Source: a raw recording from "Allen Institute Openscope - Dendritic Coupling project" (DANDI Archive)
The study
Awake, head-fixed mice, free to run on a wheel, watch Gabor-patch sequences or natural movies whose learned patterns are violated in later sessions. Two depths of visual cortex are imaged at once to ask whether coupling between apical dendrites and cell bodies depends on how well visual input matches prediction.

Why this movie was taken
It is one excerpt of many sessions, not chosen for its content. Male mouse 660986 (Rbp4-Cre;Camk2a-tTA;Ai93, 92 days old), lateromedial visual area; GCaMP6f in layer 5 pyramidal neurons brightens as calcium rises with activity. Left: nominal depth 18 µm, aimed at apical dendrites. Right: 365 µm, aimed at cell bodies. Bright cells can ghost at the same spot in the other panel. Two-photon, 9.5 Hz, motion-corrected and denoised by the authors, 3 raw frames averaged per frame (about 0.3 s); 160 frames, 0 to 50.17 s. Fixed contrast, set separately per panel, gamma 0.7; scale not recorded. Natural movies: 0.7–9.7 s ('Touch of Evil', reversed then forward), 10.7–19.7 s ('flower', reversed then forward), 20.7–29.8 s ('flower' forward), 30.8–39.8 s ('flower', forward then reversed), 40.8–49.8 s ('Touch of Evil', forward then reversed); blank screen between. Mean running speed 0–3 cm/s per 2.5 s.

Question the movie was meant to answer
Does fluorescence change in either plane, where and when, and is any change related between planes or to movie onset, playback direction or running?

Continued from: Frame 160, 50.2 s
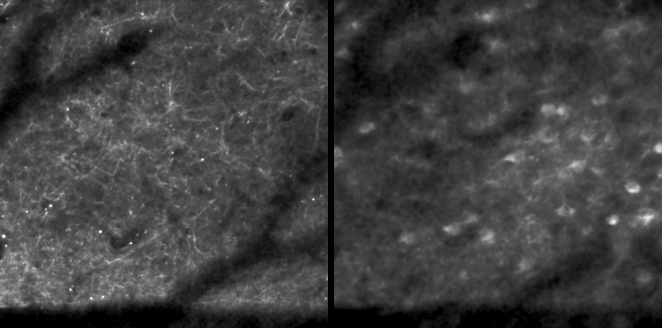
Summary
Layer 5 pyramidal neurons join deep cell bodies to apical tufts in layer 1, where feedback generally arrives. Spikes can travel up to the tuft, and tuft calcium spikes can promote bursts, so the compartments can act together or apart. Here activity had two layers. Discrete events were sparse and kept changing hands: tuft branches often lit up and dimmed within about a second, probably through regenerative events, while strongly active somata usually faded over 1–3 s as calcium cleared. Beneath them, diffuse neuropil calcium rose and fell in both planes together. Discrete events rose in both planes at 2.2, 6.3, 15.8, 23.0–23.3 and 32.2 s. Mainly dendritic events occurred at 9.5, 11.4, 14.5 and 48.3 s, and strong somatic events without a visible tuft partner at 8.2, 19.2 and 30.3 s. Near-silence intervened at 25.9, 36.0 and 45.4 s. By 50.2 s both planes were close to their starting state, slightly dimmer, apart from a few raised somata.

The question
Partly answered. Fluorescence clearly changes in both planes: tufts at 14.5 s, a soma at 18.6 s, both at 32.2 s. Onset matters: after all five onsets diffuse signal rose in both planes within 0.6–1.7 s, by roughly 1–4% of raw signal, more consistently than at shifted times, and it usually sank around the blanks. The same mouse's previous-day session repeated this at its five onsets; another mouse did not show it. Ghosts contribute to the shared diffuse signal (deep copies of thin branches carry about 5–15% of the shallow change), so the deep plane's own share is uncertain, but single somata also joined after several onsets. Direction is not established: presumed switches were followed by a large rise near 15.5 s, a mainly shallow one near 6 s, a modest one near 46.4 s and none near 35.3 s. Diffuse signal was somewhat higher in the 2.5 s bins with running of 2–3 cm/s (r about 0.6, 20 bins), but these overlap onsets and switches, and bursts at 23 and 32 s came with the mouse still; running's role is unproven. Planes are related in time, but no tuft can be assigned to a soma.

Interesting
1. A set of left-of-centre tuft branches, a branch along the upper-left vessel and a soma at the upper right edge rose in the same frame at 15.8, 23.0 and 32.2 s (r about 0.8 over the excerpt). All three fall in presumed forward 'flower', 0.6–2.3 s in; a lower-left soma rose in each passage too, and the long process beside the vessel in two. This may be one oblique neuron plus co-tuned cells. Confidence in co-activation is high, in content tuning low, because latency varies and there are three passages. Many repeats with exact frame timing and shuffled scenes would test it.

2. The upper-right fork saturated at 5.4, 6.3–6.9, 16.1–17.0, 37.5–37.9 and 42.0–42.6 s, but the soma just beneath it fired strongly only at 6.3–6.9 s. Position alone therefore does not identify a partner. They are probably different neurons, since tuft events without a somatic event are rare in single layer 5 cells of primary visual cortex [PMC6974354]. Confidence is moderate. Sparse labelling and a z-stack tracing the trunk would decide.

3. The central soma that saturated at 18.3–18.6 s is not distinguishable at 0.0, 14.5 or 50.2 s, whereas several somata bright at rest changed little. Resting brightness may report indicator level or resting calcium more than responsiveness, so selecting cells by baseline would miss some. Confidence is moderate. Activity-based segmentation with a structural red label, or targeted electrical recording, would test it.

